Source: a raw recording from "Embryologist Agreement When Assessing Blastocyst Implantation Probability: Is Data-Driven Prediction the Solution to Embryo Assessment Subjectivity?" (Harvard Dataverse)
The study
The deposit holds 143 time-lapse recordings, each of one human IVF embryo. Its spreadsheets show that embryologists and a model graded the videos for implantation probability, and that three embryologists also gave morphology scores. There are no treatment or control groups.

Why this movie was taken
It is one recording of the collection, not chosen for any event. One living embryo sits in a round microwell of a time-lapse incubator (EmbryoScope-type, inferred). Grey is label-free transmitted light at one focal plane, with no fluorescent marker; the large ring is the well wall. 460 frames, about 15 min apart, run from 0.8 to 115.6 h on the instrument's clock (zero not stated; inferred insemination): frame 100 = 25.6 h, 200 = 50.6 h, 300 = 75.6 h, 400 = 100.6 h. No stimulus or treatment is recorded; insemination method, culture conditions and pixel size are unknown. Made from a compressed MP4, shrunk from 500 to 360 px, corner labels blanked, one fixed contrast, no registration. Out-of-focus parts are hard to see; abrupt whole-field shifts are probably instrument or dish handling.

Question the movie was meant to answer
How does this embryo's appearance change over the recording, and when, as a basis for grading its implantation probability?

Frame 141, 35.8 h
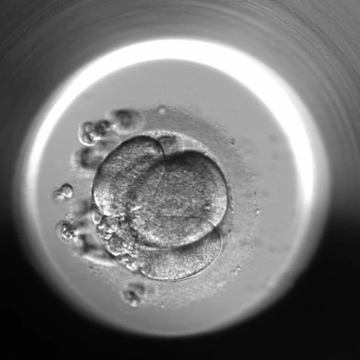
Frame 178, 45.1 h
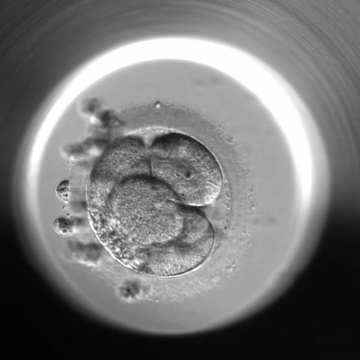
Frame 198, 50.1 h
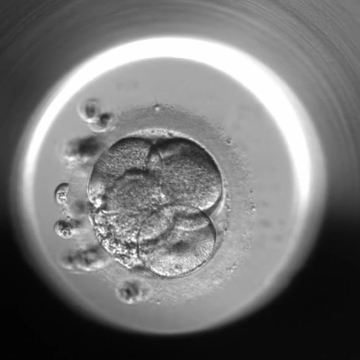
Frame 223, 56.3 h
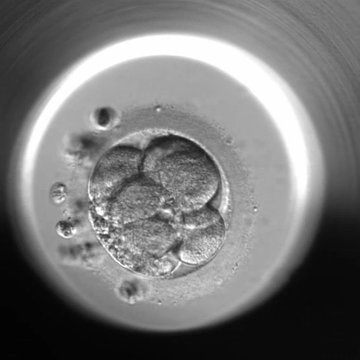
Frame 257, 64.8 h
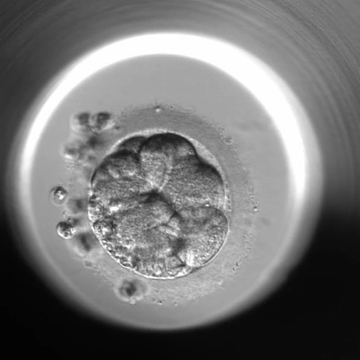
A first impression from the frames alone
An eleven-hour lag between presumed sister blastomeres does not visibly delay blastocyst expansion. Seen: one division makes three cells near 33.3 h, and the large remaining cell divides only near 44.9 h. Compaction still starts near 77 h, lasting cavitation near 98 h, and width peaks at 109.9 h. Known: second-round divisions in human embryos usually fall within a few hours of each other, and work in other mammals suggests compaction and cavitation can follow a clock partly independent of cell number. Inference: the blastocyst programme ran on time while one lineage lagged, so the delayed half may contribute fewer cells or be biased to one lineage. The lineage itself is inferred, mainly from the similar sizes of the later four cells and from an inclusion carried through the late division.

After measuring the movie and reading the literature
Late-dividing early cell, yet blastocyst on time
In one human embryo, one of the first two cells probably divided about 11.5 hours after its sister, and the embryo still compacted, formed a cavity and expanded at ordinary times, but a single embryo cannot show that the delay had no effect.

What cannot be shown comes first. Saying that a late division did not delay the blastocyst needs many embryos with different lags. Here there is one lagging embryo and one synchronous embryo that also expanded. The claim is therefore narrowed to this: one embryo had a long three-cell stage and later reached each stage at an ordinary time.

After first cleavage two cells lie largely on top of each other (frames 101-130). Between frames 130 and 131 (33.3 h) a division occurs, leaving a left, a lower and one large cell by frames 132-134. The large cell divides at frames 177-178 (44.8-45.1 h). The 11.5 h gap is seen directly.

That the large cell is the undivided sister is inferred. For it: diameter 92-96 px, one daughter of 71-80 px where an equal split predicts 75 px, and a lower cell (about 70 px) too small to be the former rear cell (about 115 px wide by eye). Against it: the large cell is near half of the contracted zygote but near a third of the uncontracted one; the upper-right daughter fits at 86-90 px, which breaks volume conservation if taken literally; left and large cells look like fresh sisters at frames 131-132; and a hidden cell is possible from frame 183. All sizes come from one compressed focal plane, which could hide a cell or misstate a volume. It could not create an 11.5 h gap in which the shape changes smoothly, and every source frame is kept.

Compaction runs over 77-80 h with later bulging, a lasting cavity appears at about 97-98 h, and the outline grows from about 100 h to a plateau at 108-110 h. TYPJ_227, four cells within about an hour, compacts at about 81-82 h and cavitates at about 97 h. QQBV_283 was synchronous yet made no clear blastocyst; VBLI_233 cannot be scored.

The nearest opened paper gives 2.4 +/- 4.7 h for the three-cell stage and 100.2 +/- 7.4 h for start of blastulation in transferred blastocysts, so this embryo lies at about 2 SD for the first and at the mean for the second. Across 3,354 embryos asynchrony predicts poorer blastocyst formation and quality, so this case must not be generalised. A link between division order and epiblast share is already published. What remains is one illustrated case. A skipped division in the slow cell is not excluded, but nuclei are unreadable. The dataset record does not mention asynchrony and the source paper was not found in open text.

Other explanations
1. The large cell was born at 33.3 h by unequal division of the front cell, and the rear cell survives as the lower cell. FOR: in frames 131-132 left and large lobes look like freshly separated sisters in one focal plane; 33.3 to 45 h would then be an ordinary-length cycle. AGAINST: the lower cell (about 70 px) is too small for a rear cell about 115 px wide, and the large cell alone has nearly a half-cell's volume. About 0.13.
2. Hidden fourth cell, or fusion/failed cytokinesis near 33 h so that the large cell skipped one division. FOR: about 20 h between its divisions, roughly twice its sister's (first cleavage is out of plane, so only approximate); overlapping outlines in the middle region from frame 183. AGAINST: no fusion or extra furrow seen; nuclei unreadable, so this test gave nothing. About 0.1.
3. Artefact of spliced frames or focus jumps. AGAINST: shape evolves smoothly over frames 133-176 and the furrow is seen in successive frames. Under 0.02.
4. The lag did delay this embryo from a faster course. Not excluded: t3 was early (33.3 h against 37.6 +/- 5.5 h) and t4 late (about 45 h against 40.0 +/- 5.4 h), and one embryo has no counterfactual.

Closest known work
Nearest: PMC4074839 (opened by passages): human time-lapse, 648 transferred blastocysts; s2 2.4 +/- 4.7 h in transferred against 5.3 +/- 8.9 h in discarded embryos, with tSB/tBL/tEBL. Same: some good blastocysts must have had long s2 (inferred from the SD). Differs: group means; the passages read give no regression of cavitation time on s2 and no lineage. Left as new: one illustrated embryo only.
PMC4294863 (opened by passages): cleavage synchrony in 3,354 embryos predicts blastocyst formation and quality. Same variable; differs: population effect, asynchrony generally worse, which speaks against reading the lag as harmless in general.
PMC11151110 (opened by passages): larger two-cell blastomere divides first; cites Junyent 2024 that progeny of the first-dividing blastomere give more epiblast. Already covers the lineage-bias inference.
PMC5081708 (opened by passages): cell-cycle genealogy in 101 embryos; mean cycle-2 gaps 0.2-0.6 h across variants, so this lag is unusual.
PMC6955590 (opened by passages): compacted morula 86.1 h, regular blastocyst 105.0 h in the pregnancy group.
PMC9604948 (not opened, abstract): bovine embryos sorted as synchronous or asynchronous, with blastocyst transcriptomes.
PMC4831697 (not opened, abstract opening): division behaviour, day-3 cell number and potential.

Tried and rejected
Averaging registered frames to see nuclei: none countable. Radial circle fit of the blastocyst failed and was replaced by texture segmentation, which includes zona and debris. Dark smears in the rear and lower cells not used: similar smears lie near the same place before and after division and may be out-of-focus objects. Upper-right daughter fits (86-90 px) run against volume conservation and are reported, not used. Searches for compaction or cavitation independent of cell number gave nothing directly on point. Not run: regression over the 143 recordings; other focal planes; lineage labels.

